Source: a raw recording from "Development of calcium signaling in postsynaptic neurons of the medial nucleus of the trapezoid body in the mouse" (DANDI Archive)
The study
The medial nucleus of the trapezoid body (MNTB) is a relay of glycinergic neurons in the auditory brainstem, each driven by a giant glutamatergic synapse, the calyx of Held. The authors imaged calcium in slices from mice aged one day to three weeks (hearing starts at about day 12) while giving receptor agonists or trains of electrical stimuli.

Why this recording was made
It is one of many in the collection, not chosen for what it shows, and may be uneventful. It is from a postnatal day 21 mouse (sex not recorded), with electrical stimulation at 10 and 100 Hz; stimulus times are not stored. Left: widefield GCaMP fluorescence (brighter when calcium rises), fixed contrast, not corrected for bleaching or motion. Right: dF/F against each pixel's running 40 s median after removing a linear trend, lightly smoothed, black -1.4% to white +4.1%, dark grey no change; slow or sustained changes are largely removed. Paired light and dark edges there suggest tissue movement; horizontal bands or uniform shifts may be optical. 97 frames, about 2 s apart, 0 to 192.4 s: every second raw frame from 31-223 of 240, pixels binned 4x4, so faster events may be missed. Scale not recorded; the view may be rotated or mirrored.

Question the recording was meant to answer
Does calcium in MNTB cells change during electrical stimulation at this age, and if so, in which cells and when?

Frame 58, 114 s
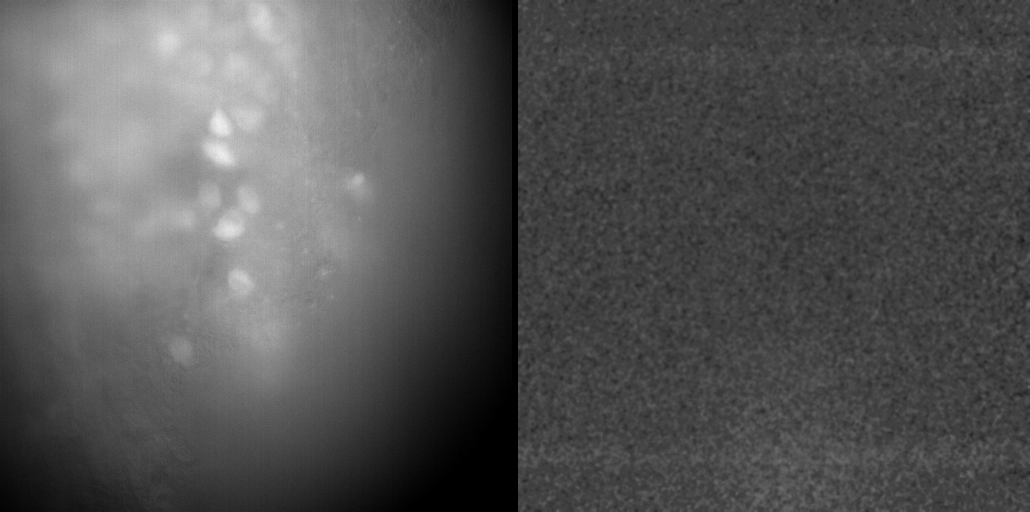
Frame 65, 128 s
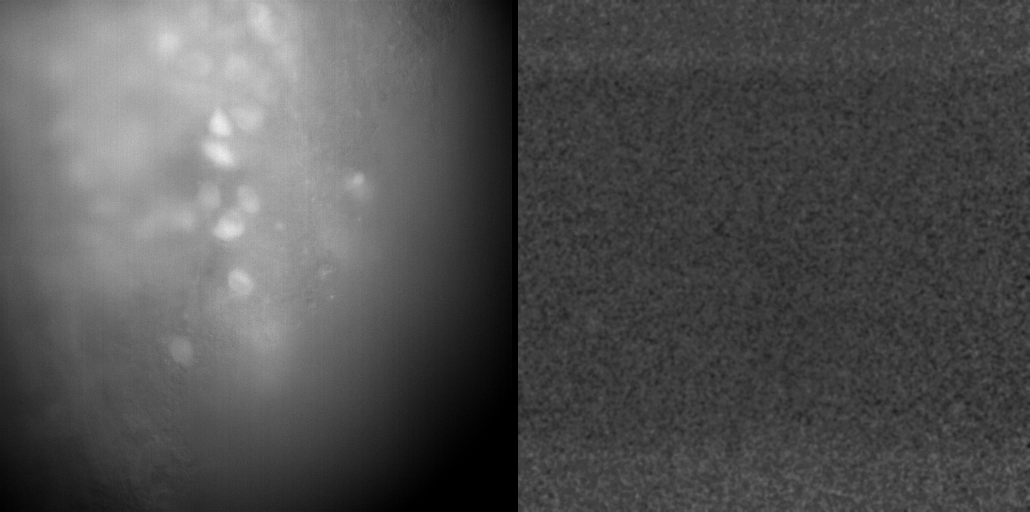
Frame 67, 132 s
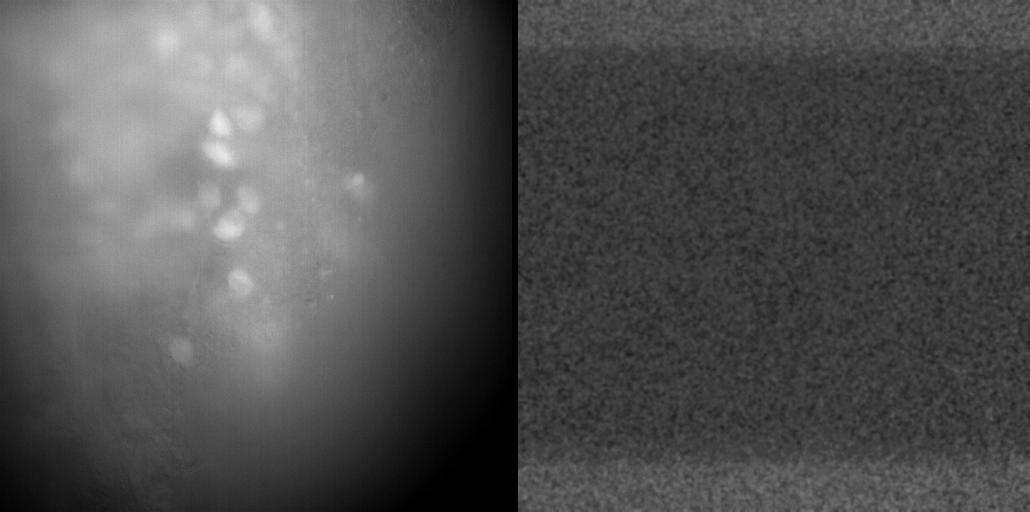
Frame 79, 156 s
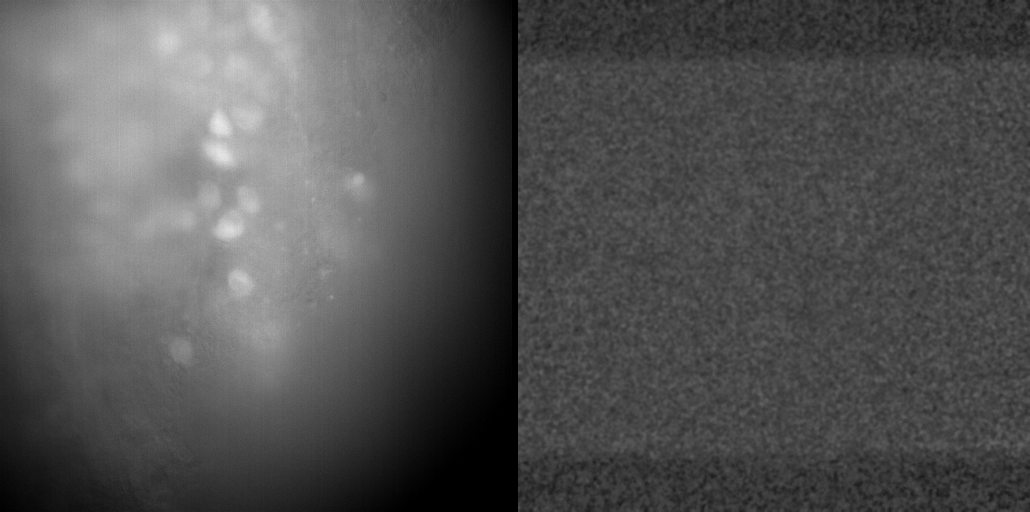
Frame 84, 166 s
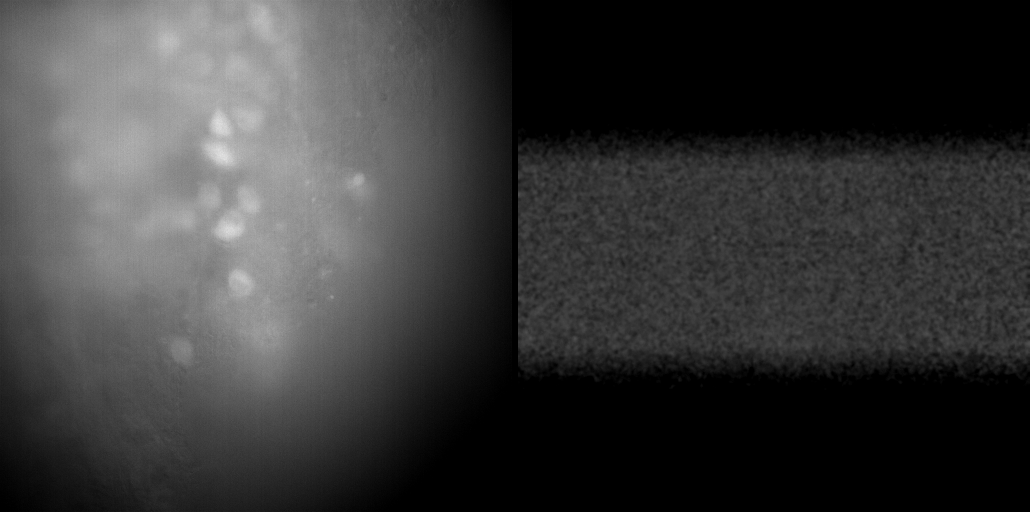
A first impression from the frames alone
A single rounded local transient, wider than a soma, with a fast rise and slow decay. Seen: the patch is absent at 132 s and clear at 136 s. By the earlier notes it begins at 134 s, peaks at about 0.4% and fades to a trace by 144-146 s. It is confined in both directions, has no dark partner, and appears while the slice is still and other somata are level, so neither the shared bands nor movement explains it. Established: a rise within seconds and a decay over about ten seconds suits calcium in an astrocyte, or a large slowly cleared load in a neuron. Inference: its width, about two somata, and its offset suggest a cell below the focal plane, or the territory of a glial cell around the soma rather than the soma itself. It is one event, so spontaneous activity is as likely as evoked activity.

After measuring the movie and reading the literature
One lone local calcium flash, two cells wide
In one brainstem slice from a three-week-old mouse, a single round patch about two cell bodies wide brightened by about half a percent and faded over about ten seconds while the other spots measured showed no clear change; which cell produced it could not be tested.

What made the patch is untested: no depth section, cell marker or stimulus times exist for this file, and the one shape test available was inconclusive. What follows concerns one event in one slice.

At 134 s a rounded patch starts to brighten; it peaks at 136 s and is a trace by 144-148 s. It is real. It is in the left panel, before any dF/F or running median, at +0.44% against still-frame noise of 0.03%; its 4-frame mean, 0.34%, is six times the largest in 128 control discs. Drift is at most 0.15 px, there is no dark edge, and of 33 ROIs only the two inside the patch follow it. Binning and skipping every second raw frame cannot create it, though they hide its rise. A drifting particle is not formally excluded.

The first reader's size, amplitude and timing hold. The place needs refining: the patch, about 51 px wide against about 25 px for a soma, covers the lowest bright soma as well as tissue to its right, with equal brightening on and beside the cell. It is filled. All radii peak together, so it does not spread; an apparent late glow above it did not survive detrending and controls. Decay takes 5-8 s.

GCaMP6f is expressed through GlyT2-Cre, marking glycinergic neurons, and imaging was widefield. The likeliest source, by inference and at about 50%, is one labelled neuron out of focus. Against it are the slow decay and faint lobes. Glial territory (about 22%) fits width and time course, and astrocytes wrap MNTB neurons (PMC5979592), but it needs Cre activity in glia; the authors note unknown levels of Cre activity. The in-focus soma with its dendrites (about 15%) is supported by a soma-shaped component above far controls, but the same template scores nearly as high beside the soma and drifts by as much.

It repeats cleanly in none of five other movies. In the same animal's 50 Hz movie, same field, this place stays flat. Other isolated spots come with drift or bands, and one that seemed to match was a sustained step made to look transient by the running median.

The nearest paper is the source, PMC13679670, which averages in-focus somata and in the passages read reports no lone, wide or spontaneous event. What is left as new is small: one genuine local calcium transient of unknown cell and cause. Full-rate raw frames with stimulus times, the red channel and a z-stack would decide it.

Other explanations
1. Astrocyte or other glial territory around the soma, about 22%. For: time course, width about 33 um, perisomatic position; astrocytes wrap MNTB neurons (PMC5979592). Against: GCaMP is under GlyT2-Cre; GlyT2 is described as neuronal and GlyT1 as mainly glial (abstracts). The authors note 'unknown levels of Cre recombinase activity', so stray glial labelling is not excluded. Untested: no marker.
2. The in-focus soma with its dendrites, about 15%. For: a soma-shaped component of about 5-7 units in 68-72 (4 fits with SE about 1.6), 7.2 against SD 1.1 in far positions. Against: the template gives 5-6 also at 30 px to the right, where no soma shows; its trace drifts from -5 to +7 over f56-89; the brightening is equal beside the soma. Undecided.
3. Local glycinergic neuropil or terminals, about 8%. For: lobes. Against: compact outline. Untested.
4. Artefact (band, movement, particle, running-median baseline), about 5%. Against: confined in two directions, fixed in place over five frames, drift at or below 0.15 px, present in uncorrected intensity. A particle is not excluded without a reference channel.

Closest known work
Nearest: PMC13679670 (opened). Same: preparation, GCaMP6f, P21, stimulation at 10/50/100 Hz, calcium rises in MNTB somata. Differs: averages of in-focus somata; here one lone patch wider than a soma. What is left as new is only that one such event occurs, n = 1.
PMC5979592 (opened, passages): astrocytes next to the calyx wrap MNTB neurons. Same: plausible glial geometry. Differs: patch clamp and pH dye, no GCaMP events.
PMC11232372 (opened, passages): in acute neonatal cortical slices, calcium-loaded injured neurons do not join evoked activity. Differs: persistent load, not a transient.
PMC9304775 (opened, searched for Slc6a5/GlyT2/Slc6a9, no match): MNTB single-cell RNA-seq; does not settle whether glia express the driver.

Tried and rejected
Movement: rejected, no drift step or dark partner. Processing artefact: rejected, event present in the left panel without dF/F or running median. Frame skipping and binning: cannot create a five-frame event but hide the rise and fine shape. Field-wide train response: not seen, 2 of 33 ROIs, both in the patch. Ring sparing the soma: rejected. Outward spread: one zone above the patch seemed to brighten late (0.16-0.18%); after detrending and local background it was 0.08%, reached by 2 of 68 controls, and radii peak together, so spread is not supported. Soma-specific component: undecided. Disc versus Gaussian: inconclusive. Earlier brightening at 66-76 s: paired movement edges, not this patch. The P14 event in 16244183 looked like a replicate but is a sustained step.

